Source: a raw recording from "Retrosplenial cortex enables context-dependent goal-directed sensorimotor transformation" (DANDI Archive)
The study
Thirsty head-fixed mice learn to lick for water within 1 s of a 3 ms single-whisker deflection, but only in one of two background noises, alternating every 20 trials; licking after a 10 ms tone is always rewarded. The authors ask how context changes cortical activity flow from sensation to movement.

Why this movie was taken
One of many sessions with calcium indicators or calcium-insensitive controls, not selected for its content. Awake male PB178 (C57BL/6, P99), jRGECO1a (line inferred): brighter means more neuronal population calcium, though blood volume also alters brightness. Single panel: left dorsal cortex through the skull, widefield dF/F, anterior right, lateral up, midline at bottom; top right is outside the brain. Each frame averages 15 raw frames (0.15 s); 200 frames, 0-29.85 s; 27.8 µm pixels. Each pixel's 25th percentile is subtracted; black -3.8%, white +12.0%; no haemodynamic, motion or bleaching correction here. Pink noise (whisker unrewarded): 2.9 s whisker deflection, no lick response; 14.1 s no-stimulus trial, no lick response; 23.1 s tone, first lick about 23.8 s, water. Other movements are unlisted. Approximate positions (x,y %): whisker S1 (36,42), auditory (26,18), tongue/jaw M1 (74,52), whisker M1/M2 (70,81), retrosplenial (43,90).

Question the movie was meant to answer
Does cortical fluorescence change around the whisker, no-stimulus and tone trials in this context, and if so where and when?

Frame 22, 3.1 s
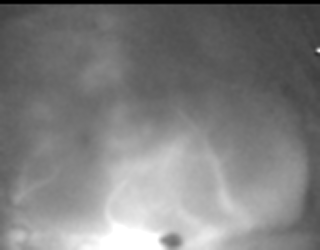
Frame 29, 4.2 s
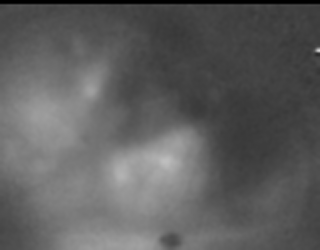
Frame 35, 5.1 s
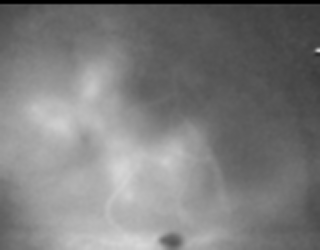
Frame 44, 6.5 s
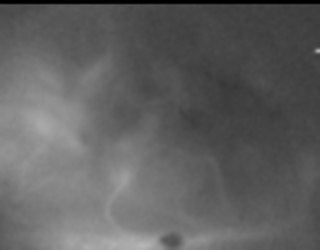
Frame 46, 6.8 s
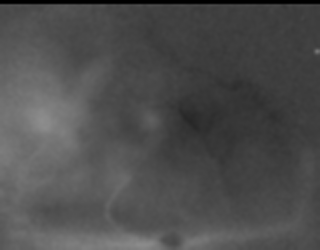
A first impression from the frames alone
The same body territory dominates after an unrewarded touch, without a listed stimulus, and after a rewarded tone before the first lick. Seen: a block with a sharp oblique lateral border ignites one frame after the touch focus (3.1 s), re-forms at 5.4-5.8 s, and follows the tone at 23.3 s, passing the display top by 23.4 s; the first lick is about 23.8 s. After touch it far exceeds the roughly 3% whisker S1 focus. The notes record the same territory after all three whisker deflections in another session of this mouse, and only about 2% change there in calcium-insensitive controls. Established: startle, posture and arousal changes strongly modulate sensorimotor cortex. Inference: a modality-independent body or orienting reaction may be the largest cortical event in the trial and could be mistaken for sensory-to-motor flow. Feedback, preparation and arousal cannot be separated here.

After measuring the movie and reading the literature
Body-area cortex often lights up with movement signs
In 8 of 10 touches or tones in three mice a patch in the likely limb and trunk cortex brightened, usually together with image signs of movement, so it is probably a body-movement or arousal signal, though no body video was available to test this.

The test that would settle this, body video or EMG against the cortex, cannot be run here, so the cause is inferred throughout.

What is seen is solid. A patch between whisker S1 and the midline, placed by position in limb and trunk territory, climbs from under 1% to 8% in two frames after the unrewarded touch and then to nearly 12%, while the whisker S1 response at touch is about 4%. After the tone it goes from 0 to 12% before the first lick, with the same oblique border. The midline strip is brighter still in the first touch frame. The supposed third event, without a stimulus, is regrowth of at most 3.5% on a patch that never subsided. In the true no-stimulus trial nothing happens.

Across four calcium movies from three mice, a bout in the patch starts after 8 of 10 touches or tones and 0 of 5 no-stimulus trials; 4 of 12 bouts have no recent stimulus. Two tdTomato mice have none. The compact shape is not constant: several responses are mainly frontal.

Is it movement? Fine texture outside the brain flickers when the image moves. Ten of 12 bouts come with flicker. Part of that link is shared brightness: controlling for the hemisphere cuts the correlation to 0.36-0.54, and controlling for frontal cortex cuts it to 0.20 in this movie. Yet after removing brightness from the flicker, a correlation of 0.43-0.61 remains in all four calcium movies and in neither control. One bout begins before its tone, with strong flicker, and one touch without flicker gives no patch. Against this, two bouts lack flicker, 4 of 13 flicker bouts bring no patch, and 7 of the 8 stimulus-linked bouts come from trials with a lick. Only the present touch trial separates the patch from licking.

Could the image itself be deceiving? Averaging 15 raw frames blurs timing but cannot draw a bordered patch, and the percentile subtraction does not alter a rise. Motion or blood could add a few per cent, since vessel outlines appear with the patch, but comparable flicker in controls gives at most 1.9% there.

Movement with arousal is the best reading, and arousal alone the main rival. The passages read in the source paper do not describe this response; its movement controls are jaw, whisker and pupil. The nearest result, PMC8285666, already reports limb/trunk activity and movement-correlated widespread signals in a sister task; PMC9905016 and PMC13326863 show stimulus-triggered body movements. What remains is a clear single-trial caution, not a new phenomenon.

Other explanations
1. Arousal or orienting without body movement: about 15%. For: the flicker link is partly hemisphere-wide and two bouts lack flicker. Against: sharply bordered body-map shape.
2. Sensory spread from whisker S1, or RSC-to-motor context signal: about 10%. For: 8 of 12 bouts start after a stimulus and the midline strip is bright first. Against: 4 of 12 have no stimulus within 0.75 s, it follows tones, lasts seconds, absent in one touch trial.
3. Motion or blood artefact makes the whole patch: about 8%. For: vessel outlines and the dark midline spot appear with it, so part of the signal, especially the midline at fr 22, may be artefact. Against: tdTomato flicker of 1.9-2.2x gives at most 1.9% in the patch, 0 bouts above 4%, and patch minus hemisphere mean is at most 0.9 and 2.2%, against 8.1% here. Controls are different mice with unmatched movements.
4. Lick preparation: about 5%. Against: the no-lick touch trial (n=1).

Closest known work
Nearest: PMC8285666 (Esmaeili 2021, passages opened): whisker-to-delayed-lick widefield task; widespread delay activity including limb/trunk areas, largely correlated with anticipatory movements; tdTomato controls smaller, with some positive midline/frontal signals. Same: limb/trunk activity, movement-related. Differs: averages, selective for hit trials. Left as new: only a single-trial example in which the limb/trunk patch exceeds whisker S1 without licking.
PMC9905016 (Bimbard 2023, passages opened): small uninstructed body movements account for sound-evoked V1 activity. Differs in area and method.
PMC13326863 (passages opened): whole-body twitches, spontaneous or tone-triggered. Differs: auditory cortex cells.
PMC8324299 (Zatka-Haas 2021, passages opened): movement activity across dorsal cortex; wheel task.
PMC7332290 (abstract opening only, a check, not opened): movement-triggered mesoscale signals.

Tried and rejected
- Noise: rejected, rises over 5 times the largest quiet two-frame rise.
- Projection, averaging or excerpting: no projection. Averaging 15 raw frames blurs onset (order within 0.15 s unknown) but cannot make a bordered patch. Subtracting each pixel's 25th percentile shifts the baseline, not the rise within a pixel; the display limit cuts the tone peak; smoothing is 0.8 px. The 30 s excerpt, with no lick-free tone trial, limits how general this is.
- Clipping creating the border: rejected, border present in unclipped frames.
- Flicker as mere scattered light: partly true (raw r falls after regression, 0.43-0.61 remains).
- Corner mean as movement index: flat at the spot chosen; replaced by fine-texture contrast.
- Whole-map correlation as identity test: unspecific, since tdTomato maps give r 0.53-0.62; amplitude above hemisphere mean used instead.
- Searches for the Musall and Salkoff papers did not return them.

